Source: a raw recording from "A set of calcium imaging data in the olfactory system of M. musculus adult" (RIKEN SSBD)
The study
Two-photon GCaMP imaging of sensory neurons, their axon terminals in glomeruli, and mitral/tufted cells in living adult mice, comparing activity during nasal airflow and during odors at several dilutions.

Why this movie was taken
It is one odor recording of many, hexanoic acid at 1:100 (dilution inferred from the file name), in a tracheotomized mouse with artificial sniffing, one cycle per 0.6 s (inferred). GCaMP3 reports calcium in mitral/tufted cells, inferred to be dendrites in glomeruli. Both panels show the same 509 x 509 µm field (1.99 µm per pixel). Left: fluorescence in gray, lightly smoothed. Right: dF/F against the mean of 48-53 s, 4 µm blur; black no change, red to yellow to white increasing, blue to cyan decreasing. The 88 frames, 0.429 s apart with a 3-frame running mean, cover 39.9-77.3 s of an 81 s recording. Stimulus times are not recorded; onset near 55 s is inferred. There is no motion or bleaching correction, the detector offset is not subtracted, and single sniffs cannot be resolved; fast flicker or banding may be aliasing.

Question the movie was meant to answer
Does mitral/tufted cell calcium change around the inferred odor time, and if so where, when and in which direction?

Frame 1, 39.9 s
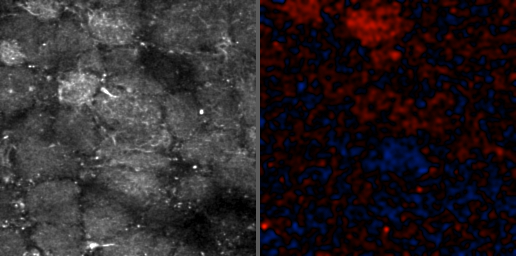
Mitral and tufted cells, the output neurons of the olfactory bulb, each send a primary dendrite into a single glomerulus. There it branches into a tuft and receives glutamate from sensory axons that, as known from other work, share one odorant receptor. Juxtaglomerular interneurons can excite or inhibit these tufts, so odor may raise or lower their calcium. Here the GCaMP3-filled tufts appear as rounded territories roughly 80-130 µm across, several with fine dendritic texture, separated by darker seams and gaps that probably hold interneuron somata, glia and vessels. Resting brightness differs between glomeruli, which may reflect expression, focal depth or resting calcium.

The experiment will ask which of these units hexanoic acid recruits or suppresses while artificial sniffing draws air through the nose. Airflow alone can drive sensory neurons mechanically, so the pre-odor bulb need not be silent.

About 15 s before the inferred onset, most glomeruli sit near their 48-53 s level. One textured glomerulus and a neighbor are modestly above it, while a patch deeper in the glomerular cluster is below it. Because these changes fill glomerulus-sized areas, they probably reflect shared ongoing or airflow-driven activity among sister tufts, although slow drift or tissue motion could contribute. None can be called an odor response.

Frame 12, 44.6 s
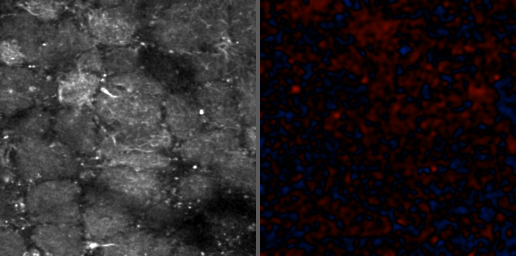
The glomeruli are fluctuating before the inferred odor time, and the textured one that began elevated shows it most clearly. Its GCaMP3 signal peaks about every 1.5 s, near 39.9, 41.6, 42.9 and 44.6 s, on a level that sinks from about 14% to 6% above reference. The fibrous neighbor loosely follows it. The deeper low patch is gone by 40.8 s and does not return, instead wavering above reference with a similar rhythm, while the large central glomerulus stays only marginally raised.

A scan this slow would turn 0.6 s sniffs into an apparent 1.5 s rhythm. Because the rhythm fills only certain glomerular territories and the tissue hardly moves, it probably reports sister tufts driven sniff by sniff through airflow-activated sensory axons, which are known to be mechanosensitive (PMC8007577); the sniff period is itself inferred, so this is not certain. The slower decline could be intrinsic bulb activity or drift. Any later odor response must exceed this wandering baseline.

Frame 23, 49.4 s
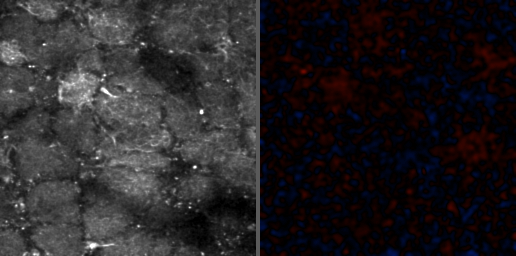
Individual glomeruli are still rising and falling on their own, about 6 s before the inferred odor onset. The large central glomerulus, only marginally raised earlier, brightens across its territory at 46.3-46.8 s. The tuft across the adjoining seam is clearly up by 46.8 s and stays up at 47.6 s, when the central one has already dropped to or just below reference. The glomerulus beyond that neighbor dips at 47.6 s, then is modestly elevated by 49.4 s, when the brightest fibrous tuft is also slightly up. The first textured glomerulus has another brief rise at 47.6 s.

Different timing on either side of a seam argues against one shared brightness change or whole-field motion. It suggests that sister tufts within each glomerulus fluctuate together, probably through common sensory input and local excitation. The dip could reflect juxtaglomerular inhibition or simply a lull in drive. The last two time points fall inside the reference window, which partly pulls them toward zero. The baseline wanders in both directions.

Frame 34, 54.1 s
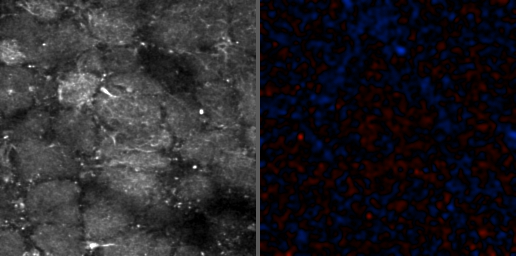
Mitral/tufted tufts are still fluctuating glomerulus by glomerulus, with no coordinated recruitment yet at 54.1 s, just before the inferred odor onset. The glomerulus that dipped at 47.6 s stays modestly raised through 50.2 s and is back at reference by 51.1 s. Its neighbor on the side toward the dark gap does the opposite: its GCaMP3 signal is low at 50.2 s, raised by 3-4% at 52.4-53.2 s and near reference by 54.1 s. The central group rises faintly at 51.1 s, and its deeper part dips at 51.9-52.4 s.

Opposite changes in adjoining units support local control of each tuft population. The dip then rise could be release from juxtaglomerular inhibition or simply varying sensory drive; calcium alone cannot separate these. The textured glomerulus also alternates low, high and low; a small bright structure nearby darkens at both lows, although the tissue as a whole hardly moves. Because most of these times belong to the reference window, positive and negative excursions are expected to balance, and the dips need not mean active suppression.

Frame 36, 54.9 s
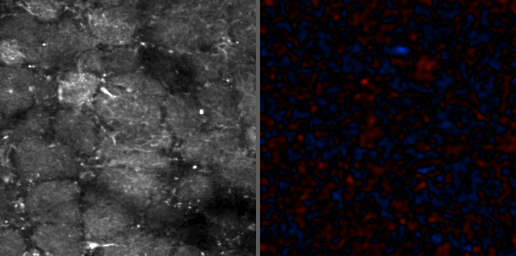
Mitral and tufted tufts have not been recruited as a group by 54.9 s, at about the inferred odor onset. The weak GCaMP3 elevation across the central glomerulus at 54.1 s breaks up and mostly fades, leaving a faint patch on one side. The slight dip in the glomeruli beyond the dark gap also drifts back toward reference. Both changes are within the earlier wandering, so they probably reflect fluctuating sensory drive and local inhibition.

The most distinct rise, about 40 µm wide, builds from 54.5 s inside the dark gap rather than over a tuft territory. With little baseline fluorescence there, few photons, blood-vessel changes or slight tissue movement could produce it. The small negative spot at the gap's edge persists beside a bright punctum, which also suggests displacement more than suppressed dendrites.

If odor has just entered the nose, transduction, synaptic transmission and GCaMP3's slow rise would delay a visible response, so this quiet does not yet mean hexanoic acid is ineffective.

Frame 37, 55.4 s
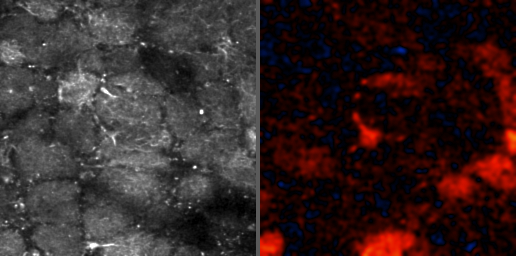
Mitral and tufted tufts are now being recruited together in a subset of glomeruli, the first coordinated rise well above the wandering baseline. By 55.4 s GCaMP3 is up by about 20-30% in the glomerulus beside the bright process at the lower margin, the corner glomerulus, the small round glomerulus beyond the central group and the adjoining one, and most strongly in a spot at the lateral edge of the field. A paler glomerulus on the opposite side rises by about 10%. A narrow band capping the large central glomerulus and a branched dendrite-like process in the seam beside it also brighten, while the rest of that glomerulus, the textured one and the brightest fibrous one stay near reference.

This patchwork fits hexanoic acid activating particular receptor types, with sensory axons releasing glutamate onto their matching tufts and local excitation probably amplifying it. Whole-field motion would not spare intervening glomeruli, although airflow-driven activity cannot be excluded without stimulus times. The three-frame average blurs onset, so these glomeruli cannot be ranked by latency. No glomerulus-sized suppression is evident yet.

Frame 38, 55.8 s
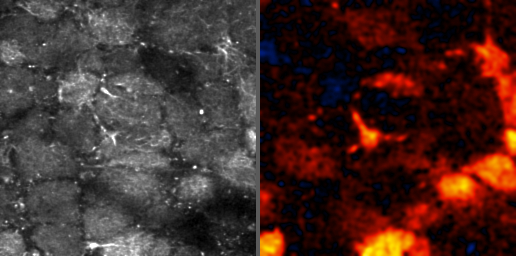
Hexanoic acid, if the inferred timing is right, is now driving the same mitral/tufted tufts harder and adding weaker ones. By 55.8 s GCaMP3 roughly doubles its rise across the lower-margin glomerulus, its corner counterpart, the small round glomerulus and the adjoining one. A narrow seam between these last two stays near reference, so calcium rises in each tuft up to its border, as expected if each is driven by its own receptor-matched axons. The textured glomerulus, which fluctuated earlier, and the rounded glomerulus above the bright lower-margin process now join at about 10%. Continued sensory input, local excitation and GCaMP3's slow rise probably all contribute.

The branched process beside the central glomerulus now stands out with several arms while the surrounding tuft stays quiet. It may belong to a single tufted cell whose input lies elsewhere. The lateral-edge signal likewise reaches a star-shaped dendritic cluster.

The brightest fibrous glomerulus and the bright one at the opposite margin dip weakly below reference. Lateral inhibition could do this, but the dips are only just reaching the edge of the earlier wandering.

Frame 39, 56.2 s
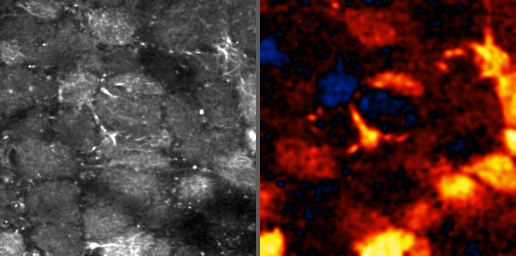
Mitral/tufted cells are now responding in both directions: excited tufts keep rising while a few glomeruli sink below their pre-odor level. The lower-margin, corner and lateral-edge groups all gain about as much again within one time step, with GCaMP3 climbing through the star-shaped dendritic cluster, its tapering arm and the tissue below. Short process segments leading from it toward the dark gap brighten too, probably dendrites of the same or neighboring cells. The small round glomerulus and its neighbor gain about half as much, perhaps nearing a balance between calcium entry and clearance. The textured glomerulus and the pale one are more weakly recruited, to just under 20%.

The brightest fibrous glomerulus is now lowered across most of its territory, as are the opposite-margin one and, more faintly, the central tuft directly beneath the bright cap. The first two now exceed their earlier wandering, which makes suppression more plausible; in other work odor lowers mitral/tufted calcium in subsets of glomeruli (PMC11908152). Juxtaglomerular interneurons driven by active neighbors could hyperpolarize these tufts or reduce transmitter release onto them, although lost spontaneous drive would look the same.

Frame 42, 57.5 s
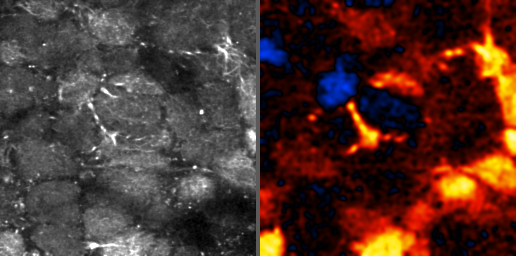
Mitral/tufted cells are passing from onset peak to a mixed, decaying response. GCaMP3 in the lower-margin glomerulus is already past its 56.2 s peak, and the corner and lateral-edge groups slip after 56.7-57.1 s, while the small round glomerulus and the adjoining one hold. The textured and pale glomeruli are the most transient, each losing about a third of its rise by 57.5 s. Sensory adaptation or growing inhibition could trim each tuft population at its own rate.

The brightest fibrous glomerulus darkens steadily to about 14% below reference and the opposite-margin one to 16%, and the weaker decrease extends through more of the central tuft while its cap stays active. This sharp boundary suggests that cap and tuft belong to different glomeruli or cells. Persistent, deepening loss beyond the earlier fluctuations strengthens the case for suppression, probably by juxtaglomerular interneurons, though reduced sensory drive remains possible. Across the seam from the central tuft, a further glomerulus is just beginning to rise.

The branched process brightens along its arm to the border of the brightest fibrous glomerulus. Its tip climbs for over a second after the main branch point levels off, too slow for electrical spread; local calcium accumulation or separate input at the tip is likelier.

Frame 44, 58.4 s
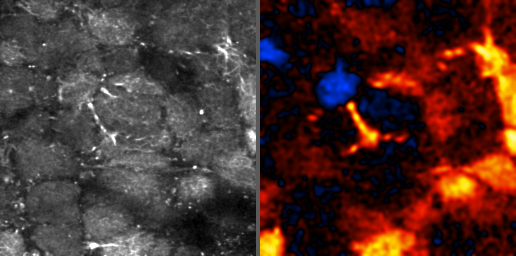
Mitral/tufted responses are now diverging in time: one glomerulus rises late while early responders lose calcium. The tuft across the seam from the suppressed central one, which began to lift at 57.5 s, climbs through 58.0 s to a clear GCaMP3 elevation of about 20% at 58.4 s, some 2 s behind the first recruitment. Weaker sensory input building over sniffs, or release from inhibition, could explain this delay. This tuft also rose spontaneously near 47 s, but only by about 6%, so a mere fluctuation is less likely.

The lower-margin and adjoining glomeruli lose about a fifth of their rise in under a second, and the small round, corner and branched-process signals fall almost as fast. The cap of the central group and the lateral-edge cluster hold better, so the decline is not a shared brightness loss. Receptor adaptation, reduced transmitter release or growing inhibition probably lets clearance outpace calcium entry at different rates.

The brightest fibrous glomerulus stays low, and the central tuft's weak decrease no longer deepens.

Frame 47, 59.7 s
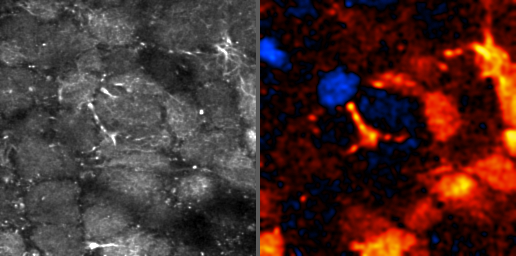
The late-recruited glomerulus is still gaining calcium, filling its territory up to a sharp border. GCaMP3 there passes 30% by 59.7 s, five times its spontaneous rise near 47 s. A rise sustained over several sniffs favors a delayed odor response over a spontaneous fluctuation, without excluding it. Slowly building sensory drive or release from inhibition could produce the delay.

The central tuft across the seam stays only slightly below reference, without a matching loss as its neighbor climbs, which gives no sign yet that the late glomerulus inhibits it. The brightest fibrous glomerulus simply stays low, and the opposite-margin one reaches about 20% below reference.

Early responders keep declining, each at its own rate. The corner glomerulus loses about a third of its remaining rise and the one adjoining the small round glomerulus about a quarter, while the small round one and the star-shaped cluster lose little more than a tenth; the lower-margin glomerulus, cap and branched process lie between. Adaptation of the sensory neurons, which in other mouse work explains much of glomerular habituation to long odors (PMC4585128), or feedback inhibition could set these rates.

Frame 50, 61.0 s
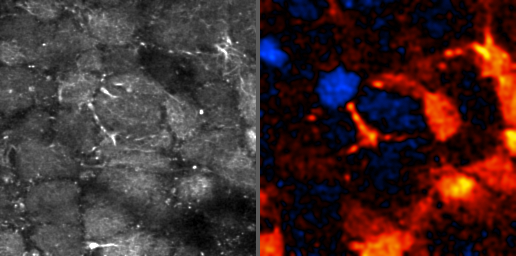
Mitral/tufted calcium is becoming more sharply divided between neighbors: the late glomerulus holds its gain while suppression deepens slightly and fills more of the central tuft. By 60.5-61.0 s GCaMP3 is lowered almost up to the seam between them, and the late tuft stays strongly raised on the other side. That timing fits inhibition recruited by the late glomerulus, but the decrease began before that glomerulus was clearly active, so its input could at most add to it. Withdrawn sensory drive would look the same.

The textured glomerulus has now lost all of its early excitation, and its neighbor farther from the dark gap drops about 5% below reference, as does some tissue below the branched process more faintly. Neither approaches the far deeper decrease of the brightest fibrous and opposite-margin glomeruli. Spreading inhibition is possible, though so small a loss could still be drift.

The lateral-edge cluster now dims clearly, and the lower-margin and corner glomeruli slip further, probably through continuing adaptation. The small round glomerulus keeps its bright core, so its earlier decline has paused.

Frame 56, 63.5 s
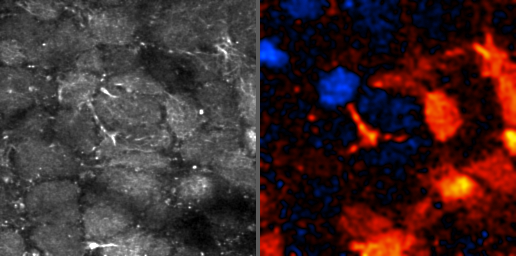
Mitral/tufted cells are in a slow decline, with tuft populations losing calcium at different rates and no field-wide collapse. The late glomerulus keeps its GCaMP3 elevation evenly to its border, near its maximum through 63.5 s. The lateral-edge dendritic cluster dims gradually, its segments toward the dark gap fade more, the corner glomerulus loses over a third of its remaining rise, and the central cap weakens. The small round glomerulus still keeps its core. Sensory drive probably persists while adaptation or feedback inhibition trims some outputs; with the stimulus times missing, odor offset cannot be placed.

The central tuft's weak decrease is essentially unchanged beside its active neighbor. The brightest fibrous and opposite-margin glomeruli remain firmly low, at about 16% and 22%. A further fibrous glomerulus, next to the textured one, has now sunk to about 10% below reference, adding a slower case of suppression.

Below the branched process, the weak decrease recedes by 61.8-62.3 s and partly returns. This tissue also wavered every second or two before odor, so its flicker probably reflects sniff-driven input sampled too slowly, rather than spreading inhibition.

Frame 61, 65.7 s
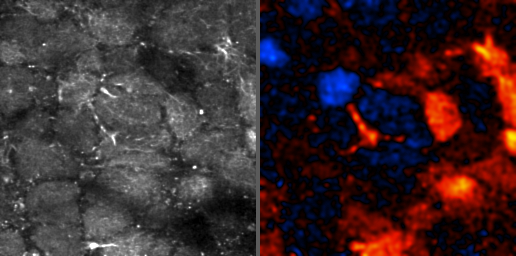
Many mitral/tufted tufts are still slowly losing calcium, but the late glomerulus and the lateral-edge group resist the decline. The late GCaMP3 elevation stays high and sharply bordered through 65.7 s, and the star-shaped cluster and tissue below it hold near their 63.5 s level. The corner glomerulus loses about 40% of its remaining rise, while the lower-margin one, the one adjoining the small round glomerulus and the branched process lose roughly a fifth to a third, and the cap of the central group breaks into weaker patches. The small round glomerulus keeps a bright core within a dimmer rim. Such unequal decay probably reflects different degrees of receptor adaptation or presynaptic inhibition, with sensory drive still present; nothing here marks odor offset.

The central tuft's weak decrease persists, as it would with steady inhibition or steadily reduced drive. Tissue between the late glomerulus and the lateral-edge group also shows faint patches below reference, which could be local inhibition or wandering baseline. The brightest fibrous, opposite-margin and slower fibrous glomeruli remain low.

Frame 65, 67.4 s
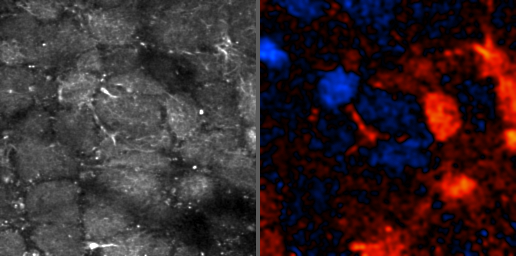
Several excited tuft populations now lose calcium faster than during the preceding slow decline, while the late glomerulus barely changes. The small round glomerulus brightens to 66.6 s, within the second-scale flicker that probably reflects aliased sniffs, then loses a third of its GCaMP3 rise by 67.4 s. Its adjoining glomerulus fades to near reference, the lower-margin and rounded glomeruli drop by more than a third, and the branched process loses about half its signal and much of its side arm. The lateral-edge cluster dims only slightly so far, and the corner glomerulus, already well decayed, takes no step.

Such a concerted loss within about a second suggests weakening sensory drive, possibly odor withdrawal, with calcium then being cleared. But one step dominates it, and the late glomerulus is spared, so a spontaneous fluctuation or stronger local inhibition remains possible.

Suppression has not lifted: the brightest fibrous and opposite-margin glomeruli stay low, and the tissue below the branched process, partly recovered at 66.6 s, sinks again by 67.4 s. If odor has ended, inhibition or reduced drive is outlasting it.

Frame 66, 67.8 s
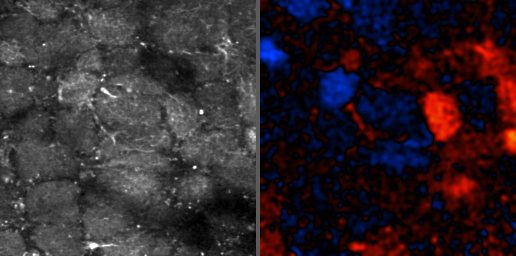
Early-recruited mitral/tufted tufts keep losing calcium together, so the drop at 67.4 s was not a single-step fluctuation. By 67.8 s GCaMP3 in the small round glomerulus falls to a weak core, the lower-margin response shrinks to a few patches, the rounded glomerulus above it reaches reference, and the star-shaped dendritic cluster dims. The branched process fades to a thin remnant of its main arm. Parallel loss in separate glomeruli favors withdrawal of shared sensory drive, probably odor offset, with calcium being cleared; the frame averaging blurs when it began.

The late glomerulus stays strongly raised to its border. If odor has ended, its tufts may have lingering receptor activation or prolonged local excitation, or this glomerulus may be driven independently of the odor. The small lateral-edge spot also holds better than the cluster above it, and the corner glomerulus simply continues its slow decay.

Suppression persists in the brightest fibrous, opposite-margin and central glomeruli, with only a hint of lifting in the first, so it does not simply mirror the excitation of the early responders. Slow inhibition or still-reduced sensory drive could maintain it.

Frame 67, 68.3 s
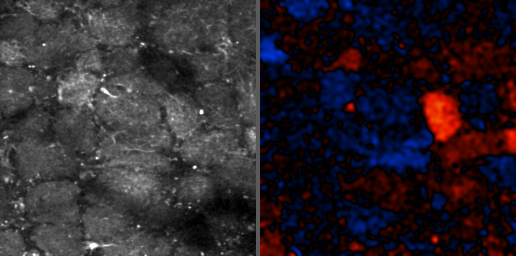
Mitral/tufted cells are now losing the last of the early excitation, and suppression begins to lift in two glomeruli. By 68.3 s GCaMP3 in the lateral-edge dendritic cluster falls to a faint haze, and the lower-margin and small round responses are nearly gone. The branched process, the rounded glomerulus and the glomerulus adjoining the small round one pass slightly below reference. This continuing shared loss strengthens the case for odor withdrawal followed by calcium clearance, with an undershoot in some early responders.

The brightest fibrous glomerulus loses about half its decrease within this step, and the opposite-margin one about a quarter. Fading interneuron inhibition or returning spontaneous drive could do this. The small glomerulus beside the first is modestly raised. The tip of the branched process at that glomerulus's border gains calcium while the rest of the process loses it, so the tip probably receives input of its own. Recovery is not general: the tissue below the branched process is slightly lower.

The late glomerulus remains fully raised, so its calcium outlasts that of the early responders, through lingering input, prolonged local excitation or odor-independent drive.

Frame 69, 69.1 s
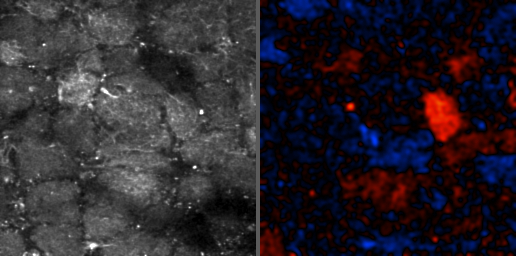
Mitral/tufted tufts are mostly back near their pre-odor calcium, suppression is lifting, and a glomerulus that ignored the odor period now becomes active. The large fibrous glomerulus beneath the central group rises to about 8%, against earlier wandering of only 1-2%, so this is probably an off-response or release from inhibition. Juxtaglomerular neurons show such off-responses and rebounds in other mouse work (PMC3578271).

The brightest fibrous glomerulus, deeply low for over 10 s, returns almost to reference by 68.7 s and stays there at 69.1 s. The opposite-margin glomerulus recovers further, and the upper central tuft loses most of its decrease. Fading interneuron inhibition or returning spontaneous drive would both fit. The tissue below the branched process stays low, so recovery is local.

The branched process sinks further below reference along its main arm, while its tip at the brightest fibrous glomerulus's border climbs to a second peak. The lateral-edge spot fades, and the early responder below it, adjoining the small round glomerulus, sinks deeper below reference, as does the lower-margin one. Inhibition or reduced excitability after strong activity could produce these undershoots. The late glomerulus dims slightly yet remains the strongest signal.

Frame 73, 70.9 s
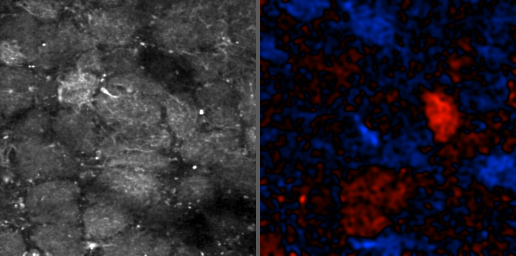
Mitral/tufted tufts are settling along separate courses after the early response: one still active, some rebounding, others undershooting. The late glomerulus dims gradually, to about 20%, but remains the strongest GCaMP3 signal at 70.9 s, with the same border, so its drive or local excitation is waning slowly. The tip of the branched process fades by 70.4 s and is gone by 70.9 s, while the main arm stays low.

The decrease below the branched process thins mainly at 70.9 s, and the opposite-margin glomerulus stays partly recovered. The textured glomerulus beside the dark gap, briefly excited at odor onset, sinks about 10% below reference by 70.0 s and stays there. The glomerulus adjoining the small round one also deepens its undershoot.

The rounded glomerulus just above the bright lower-margin process swings from below reference to about 9% above it, joining the rise in the large fibrous glomerulus. The two differ in history, since only the rounded one was excited during the odor period, which argues for separate rebound or off-responses rather than shared drift. Opposite changes this late probably reflect returning spontaneous drive and shifting inhibition.

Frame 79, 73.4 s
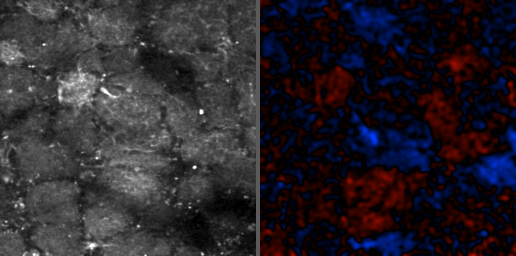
The late glomerulus is now finishing its slow loss of mitral/tufted calcium: GCaMP3 continues down from about 20% at 71.3 s and by 73.4 s is only a faint, patchy elevation. The early tufts lost most of theirs within about a second, so indicator kinetics alone cannot explain this slower end. Lingering receptor activation or local excitation that outlasted the odor probably ran down. A delayed rise with a delayed fall fits a late odor response, though independent drive is not excluded.

The brightest fibrous glomerulus moves from suppression to a modest rise of about 6% at 71.7 s, still present at 73.4 s. This slightly exceeds its pre-odor wandering and is probably rebound as inhibition fades. The large fibrous and rounded glomeruli also stay modestly raised.

The tissue below the branched process thins around 72.6 s, then sinks again by 73.4 s as its late neighbor fades, so inhibition from that neighbor is unlikely to cause this late dip. The textured glomerulus, the one adjoining the small round glomerulus, the lower-margin one and the branched arm all hold steady undershoots, more like lasting inhibition or reduced excitability than wandering baseline. Weak rises beside the late glomerulus are less certain.

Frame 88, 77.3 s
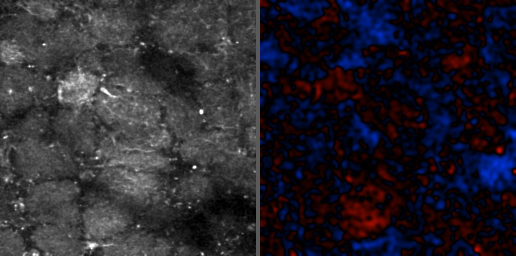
Mitral/tufted cells have ended their main odor-period response. The late glomerulus loses its remaining GCaMP3 elevation by about 74.7 s, then drifts faintly below reference. The tissue below the branched process stays low until 75.2 s, thins at 76.0 s and is at reference by 77.3 s, and the central tuft is patchily above it by 76.4-76.9 s. The central tuft had already returned to reference near 69 s, when the late glomerulus was still strongly active, so inhibition from that neighbor does not explain its course well; returning sensory drive or inhibition from elsewhere would fit better.

Baseline is not restored everywhere. The branched process's arm remains low but weakens, the lower-margin early responder keeps a negative strip, and the early responder adjoining the small round glomerulus stays firmly low, at about 13%. Reduced excitability or lingering inhibition after strong drive is plausible here. The textured glomerulus also remains low, and the small one beside the brightest fibrous glomerulus has passed from a rise to about 10% below reference. The brightest fibrous one stays modestly raised, the large fibrous one fades, and the rounded one stays up.

Overall, calcium changed in both directions by glomerulus, but attribution to hexanoic acid needs stimulus times and a blank-air trial.

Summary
Mitral and tufted cells receive receptor-specific sensory input in glomeruli, where local excitation and juxtaglomerular inhibition shape it. Before the inferred odor time, GCaMP3 calcium wandered in individual glomeruli, several with a 1.5 s rhythm that probably reflects aliased sniffs, so the bulb was not silent. From about 55.4 s, scattered tufts rose together: the lower-margin and corner glomeruli, the small round one and its neighbor, the lateral-edge dendritic cluster, the central cap and a branched process. The textured glomerulus was excited only briefly. From about 56.2 s, the brightest fibrous and opposite-margin glomeruli fell to about 17-22% below reference, and the central tuft by a few percent. A further glomerulus, across the seam from the central tuft, began rising at about 57.5 s. Early responders declined at different rates, probably through adaptation or inhibition, and most lost their remaining signal at 67.4-68.3 s, probably as the odor ended. The brightest fibrous glomerulus recovered at 68.3-68.7 s, and a large fibrous glomerulus without an odor-period response rose. The late glomerulus declined from about 69 s and was gone by 74.7 s. Undershoots and modest rises remained at 77.3 s.

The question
Yes for a change, in both directions and glomerulus by glomerulus; only partly for its cause. The 55.4 s frame shows the coordinated onset, and 59.7 s shows strong rises beside the lowered brightest fibrous and opposite-margin glomeruli, as well as the late glomerulus. By 67.8 s early excitation has mostly faded while the late rise and suppression persist; by 77.3 s the main pattern is gone. Spontaneous changes at 39.9 s were weaker and less widespread. Two repeat trials in the same field show nearly the same map, with onset and offset within about half a second, whereas their pre-odor fluctuations do not match, so the response is locked to the trial. Without stimulus times or a blank-air trial, an airflow change cannot be separated from hexanoic acid. Frame averaging blurs latencies, and the lows could reflect inhibition or lost drive.

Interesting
1. The late glomerulus starts about 2 s after the others, reaches half its rise near 58 s, and outlasts most of them by several seconds, in all three trials. Its receptor may be weakly activated and slow to shut off, or inhibition may delay it. The timing is clear, the cause uncertain. Recorded valve times, varied concentration and axon-terminal imaging would help.

2. Two of the suppressed glomeruli were among the brightest at rest, and they visibly dim in raw fluorescence at 59.7 s. High ongoing activity may be needed for calcium to fall visibly, so inhibition elsewhere could be hidden. This is moderately plausible; expression level or focus could also set brightness. Blocking GABA receptors locally, or stopping airflow, would separate inhibition from lost drive.

3. Calcium responds to the end of the stimulus too. The large fibrous glomerulus rises after 68 s, the tip of the branched process peaks a second time near 69 s, and the glomerulus adjoining the small round one, excited early, stays well below reference at 77.3 s. The same changes recur in the repeats and the tissue shifts by under 1 µm, so drift is an unlikely cause. Off-responses and rebound occur in juxtaglomerular neurons in other work (PMC3578271). Varying odor duration would test whether these follow offset.

